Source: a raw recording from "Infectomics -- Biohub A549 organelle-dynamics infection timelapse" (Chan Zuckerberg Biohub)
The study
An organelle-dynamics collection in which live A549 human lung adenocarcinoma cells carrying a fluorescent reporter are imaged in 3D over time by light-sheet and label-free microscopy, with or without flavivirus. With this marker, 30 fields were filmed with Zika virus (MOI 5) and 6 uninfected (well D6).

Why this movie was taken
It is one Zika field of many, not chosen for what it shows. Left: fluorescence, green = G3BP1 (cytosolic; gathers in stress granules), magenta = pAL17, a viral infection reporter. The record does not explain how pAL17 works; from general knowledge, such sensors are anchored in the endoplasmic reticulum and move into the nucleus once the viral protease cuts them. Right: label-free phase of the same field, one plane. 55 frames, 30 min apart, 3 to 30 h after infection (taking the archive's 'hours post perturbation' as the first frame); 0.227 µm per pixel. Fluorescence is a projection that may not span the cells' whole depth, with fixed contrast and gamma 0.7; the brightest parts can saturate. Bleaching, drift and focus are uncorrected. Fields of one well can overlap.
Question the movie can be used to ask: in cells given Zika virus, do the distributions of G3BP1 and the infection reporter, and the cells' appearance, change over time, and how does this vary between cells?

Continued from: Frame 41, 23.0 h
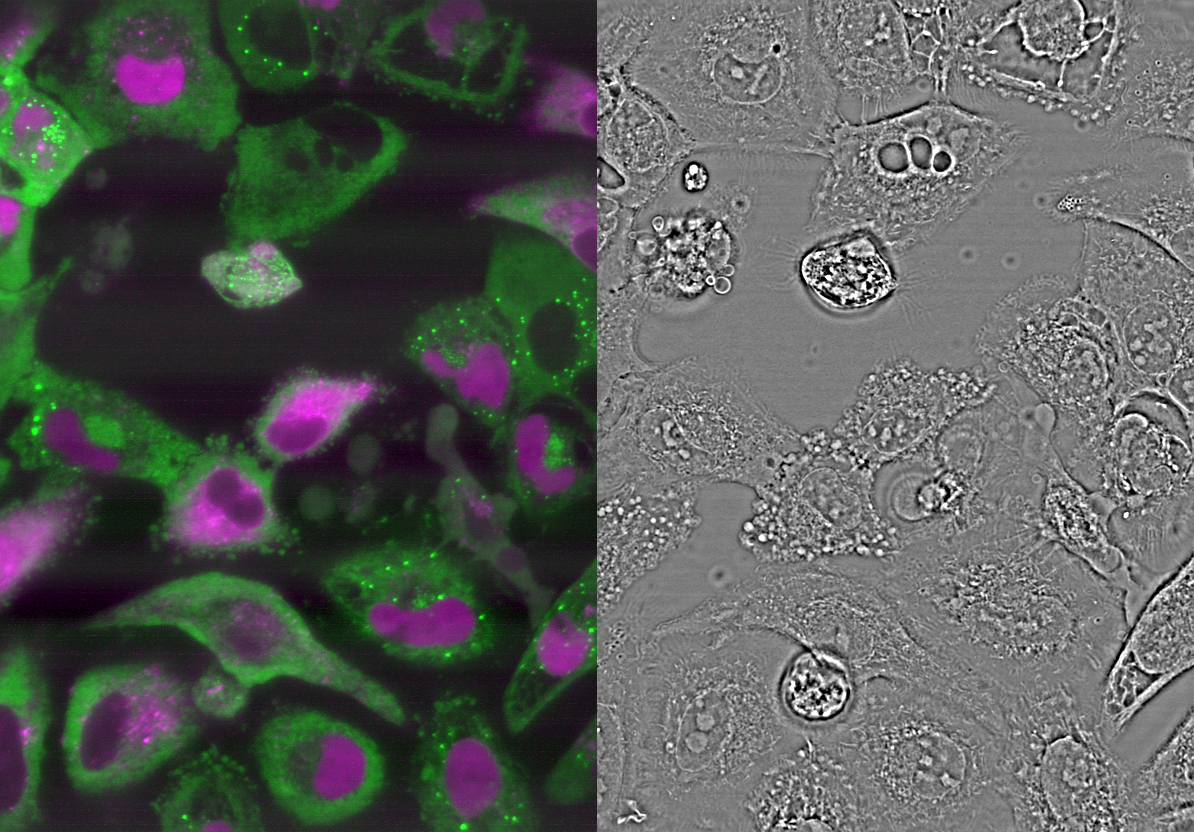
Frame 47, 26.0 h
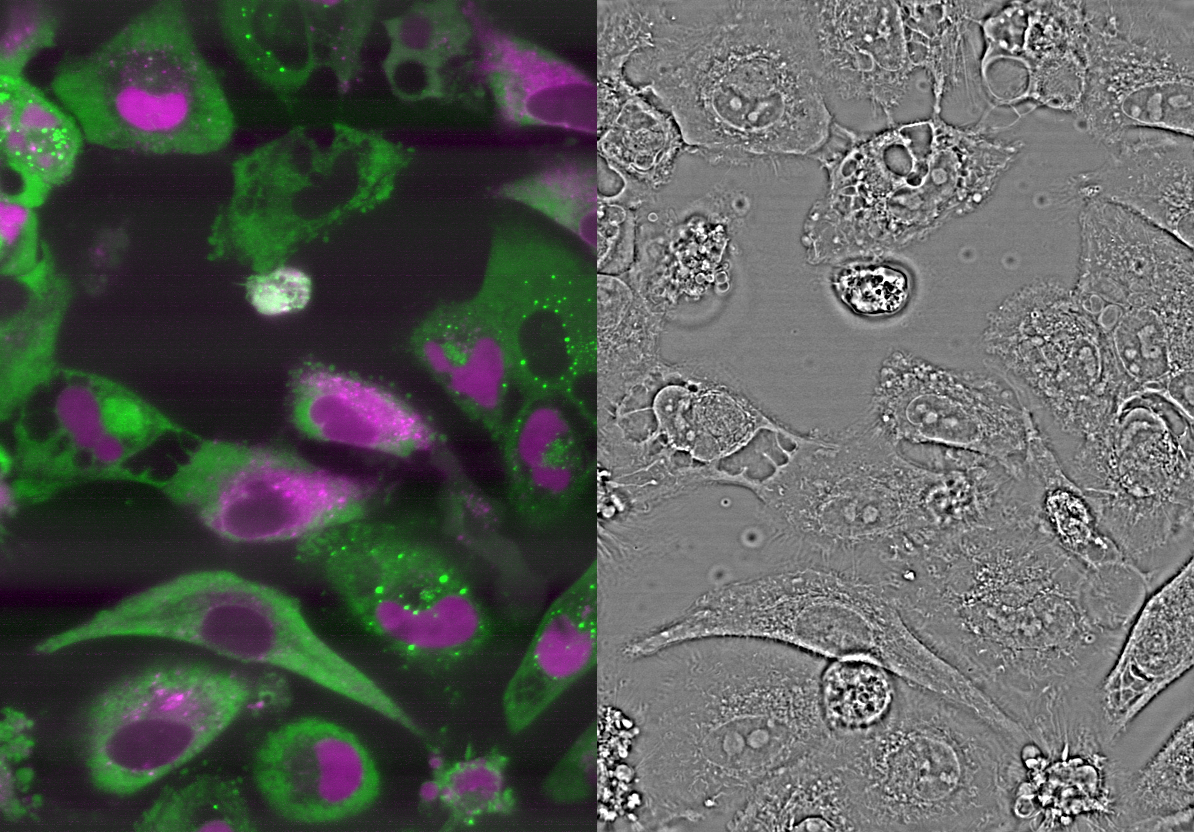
Vacuolation now leads to collapse in one cell and begins in another. The top-right cell, vacuolated for hours while attached, rounds by 24.5 h into a few huge G3BP1-free spaces separated by thin strands, then loses nuclear pAL17 and most G3BP1 by 26 h, probably through membrane rupture. The left-edge cell develops peripheral vacuoles from 23.5–24 h; they enlarge as its granules disappear, yet its perinuclear G3BP1 mass persists. Pool and granules can therefore be controlled separately. In the lobed-nucleus cell the pool rebuilds from 24 h and is bright again by 26 h, while fewer foci remain, so G3BP1 returns to the nuclear hollow within hours. The pAL17-poor vacuolated partner turns ragged by 26 h, still without foci, so visible granules are not required for damage.

The granule-bearing bottom-right cell collapses abruptly at 25.5 h, blistered and tethered by retraction fibres, consistent with apoptosis. The crescent-nucleus cell below the central pair survives with fewer, larger foci in its nuclear hollow, probably through fusion.

The central daughters keep pAL17 mainly outside their nuclei and form no granules, so susceptibility or infection timing remains strongly uneven.

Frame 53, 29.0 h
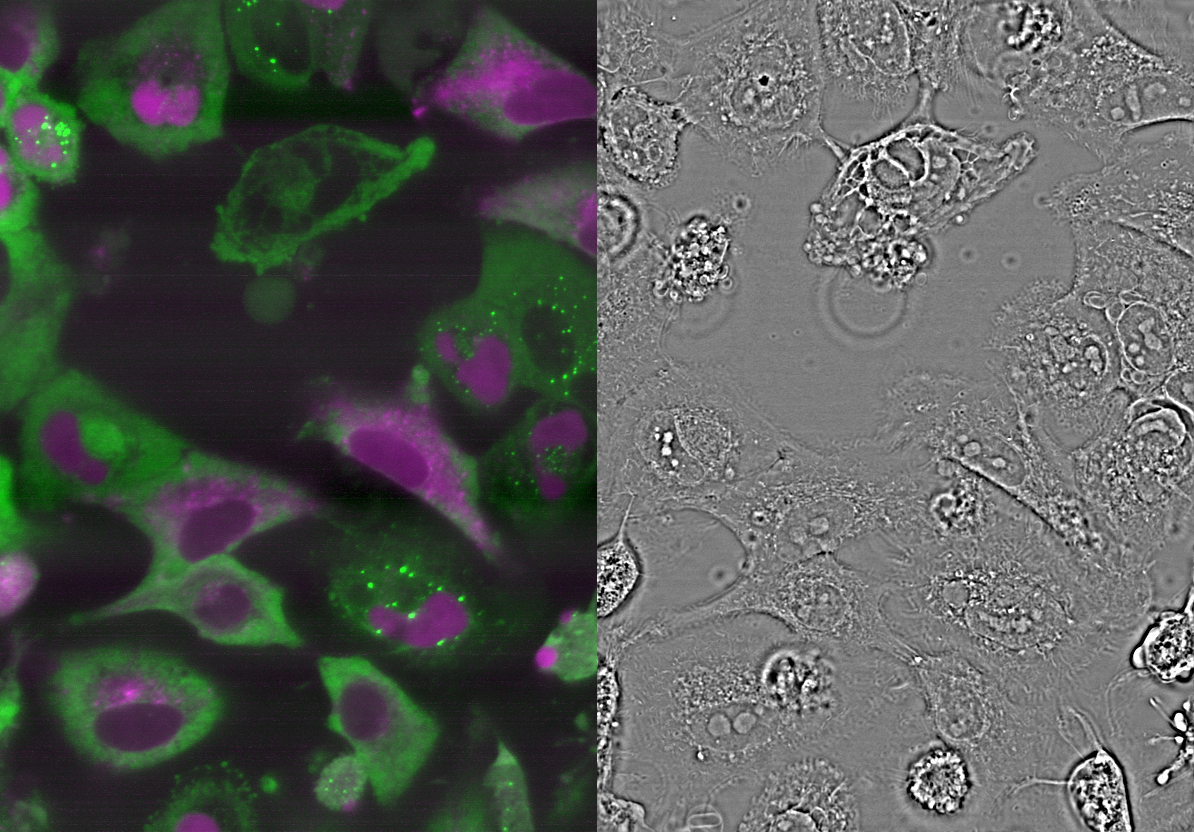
Division, recovery and death now run side by side. The slender granule-free cell, whose nucleus has not filled with pAL17, loses its nuclear boundary by 27 h, pinches in two at 27.5 h, and its daughters spread by 28 h with G3BP1 smooth and pAL17 mainly outside their nuclei. Like the central lineage, it shows neither sign of infection and still divides.

The left-edge cell's peripheral spaces shrink and are gone by about 28.5 h while its G3BP1 mass persists, so they were reversible vacuoles or gaps in a retracting margin.

Other cells die quickly, and those that had expressed reporter had filled nuclei. The collapsed bottom-right cell briefly re-elongates by 27 h but has lost its compact nuclear pAL17, is densely granular in phase and shrinks again by 28 h, so this is not recovery. The granule-bearing right-edge cell blebs by 27 h; the rounded cell with crescent-shaped nuclear pAL17 and no prominent granules shrinks into blebs by 27.5 h, consistent with apoptosis. The compact remnant of the intensely nuclear pAL17 cell loses its contents by 28 h, leaving faint blisters, probably secondary membrane rupture.

Large foci persist in the crescent-nucleus cell below the central daughters as diffuse G3BP1 dims, suggesting sustained condensation or protein loss.

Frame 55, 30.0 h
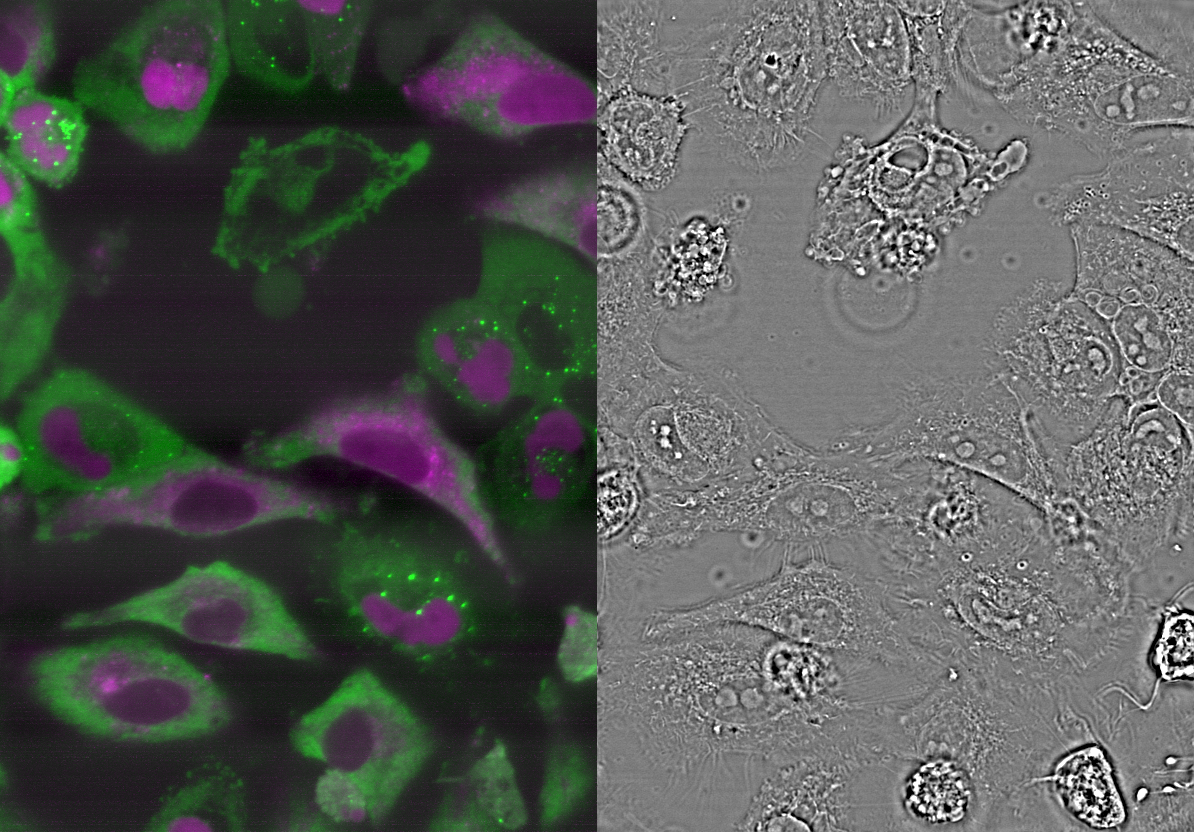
The left-edge cell abruptly trades its G3BP1 pool for stress granules. The mass in its nuclear hollow persists at 29.5 h, but by 30 h the hollow is darker than the surrounding cytoplasm, where fine foci have appeared. The lobed-nucleus cell did much the same near 23 h, and its rebuilt pool is again nearly gone by 30 h while foci remain. Pools and granules probably exchange protein: G3BP1 released from the hollow may become free to condense on untranslated mRNA. The nucleus stays crescent-shaped, so something other than G3BP1, probably replication membranes, maintains the dent.

The central daughters remain motile. One separates from the cell below and elongates beneath the left-edge cell. Both keep smooth G3BP1 and pAL17 mainly outside their nuclei. The crescent-nucleus cell keeps its large granules, and the vacuolated pAL17-poor cell stays tethered without foci.

The movie ends with sharply uneven fates. Indented, pAL17-filled nuclei accompany most of the G3BP1 remodelling, and uninfected fields of this experiment show neither pattern, so infection with reporter cleavage is the likely reading. Cleavage itself is not measured, and reporter-poor cells cannot be classified.

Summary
Zika virus replicates on ER membranes. From other work, viral RNA activates PKR in A549 cells mostly after 12 h [PMC10653888], and G3BP1 can condense into stress granules, although Zika tends to limit them [PMC6613768]. Here, the culture first divided and moved with smooth G3BP1. From about 8 h, pAL17 moved into nuclei in one cell after another: nuclei holding over 1.5 times the cytoplasmic reporter went from 1 of 15 at 3 h to 12 of 16 at 15 h. One pAL17-poor cell formed granules at 9.5 h, a reporter-expressing cell at 12 h, another at 13 h, and many more by 16 h. From about 14 h, several cells gathered G3BP1 in nuclear hollows, where replication membranes probably sit; pools and granules kept remodelling. Large vacuoles appeared from 18.5–20 h, and cells collapsed abruptly from 21 h, several with apoptosis-like blebbing or loss of contents. Cells whose nuclei stayed reporter-poor formed no granules when their pAL17 was readable, and two of them divided near 22 and 27.5 h.

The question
Yes, largely. pAL17 shifts into nuclei (8–15 h), G3BP1 goes from smooth (3 h) to foci (9.5–16 h) and perinuclear pools (14 h on), and phase shows vacuolation and collapse (19–30 h). Onset, form and outcome vary between cells. In the reporter-expressing responders that could be followed, nuclear filling came before granules, commonly by two hours or more, so no reporter jump marks granule onset. In two uninfected fields of this experiment, 0–13% of nuclei exceeded the same ratio at any time, and no comparable granules, pools or mass death were seen in the frames examined; a second Zika field repeated the nuclear shift. These changes are therefore probably due to infection. Limits: no viral stain, an undocumented sensor, and high early expression, mitosis or cell thickness can still mislead in single cells.

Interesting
1. G3BP1 pools and granules interchange. In the left-edge cell the pool came before foci (14–16 h) and vanished at 30 h as foci appeared, with the dent remaining; in the lobed-nucleus cell it dimmed at 23 h, rebuilt by 26 h and faded again by 30 h. G3BP1 may shuttle between replication sites and mRNA. The sequence is fairly secure, the mechanism speculative. Co-image dsRNA, NS3 and a second granule marker, and photoconvert G3BP1 in the pool.

2. Lineages differ in infection state through division. The 11.5 h daughters came from a cell whose nucleus had already filled, and theirs filled again within an hour; the central and slender cells' daughters stayed reporter-poor, as uninfected daughters do. The latter may be uninfected, late-infected or resistant. The contrast is secure, its cause open. Follow lineages with an uncleavable sensor, then stain for NS3.

3. Nuclear pAL17, more than granules, marked the cells at risk. The reporter-expressing cells seen to die had filled nuclei, with or without granules: the left-hand cell lost its granules and pool before collapsing, and the crescent-reporter cell had none. Yet some filled cells survived to 30 h, and the pAL17-poor vacuolated cell deteriorated without foci. Moderate confidence, few cells. Track more cells with caspase and ER markers, with and without G3BP1/2 or PKR.

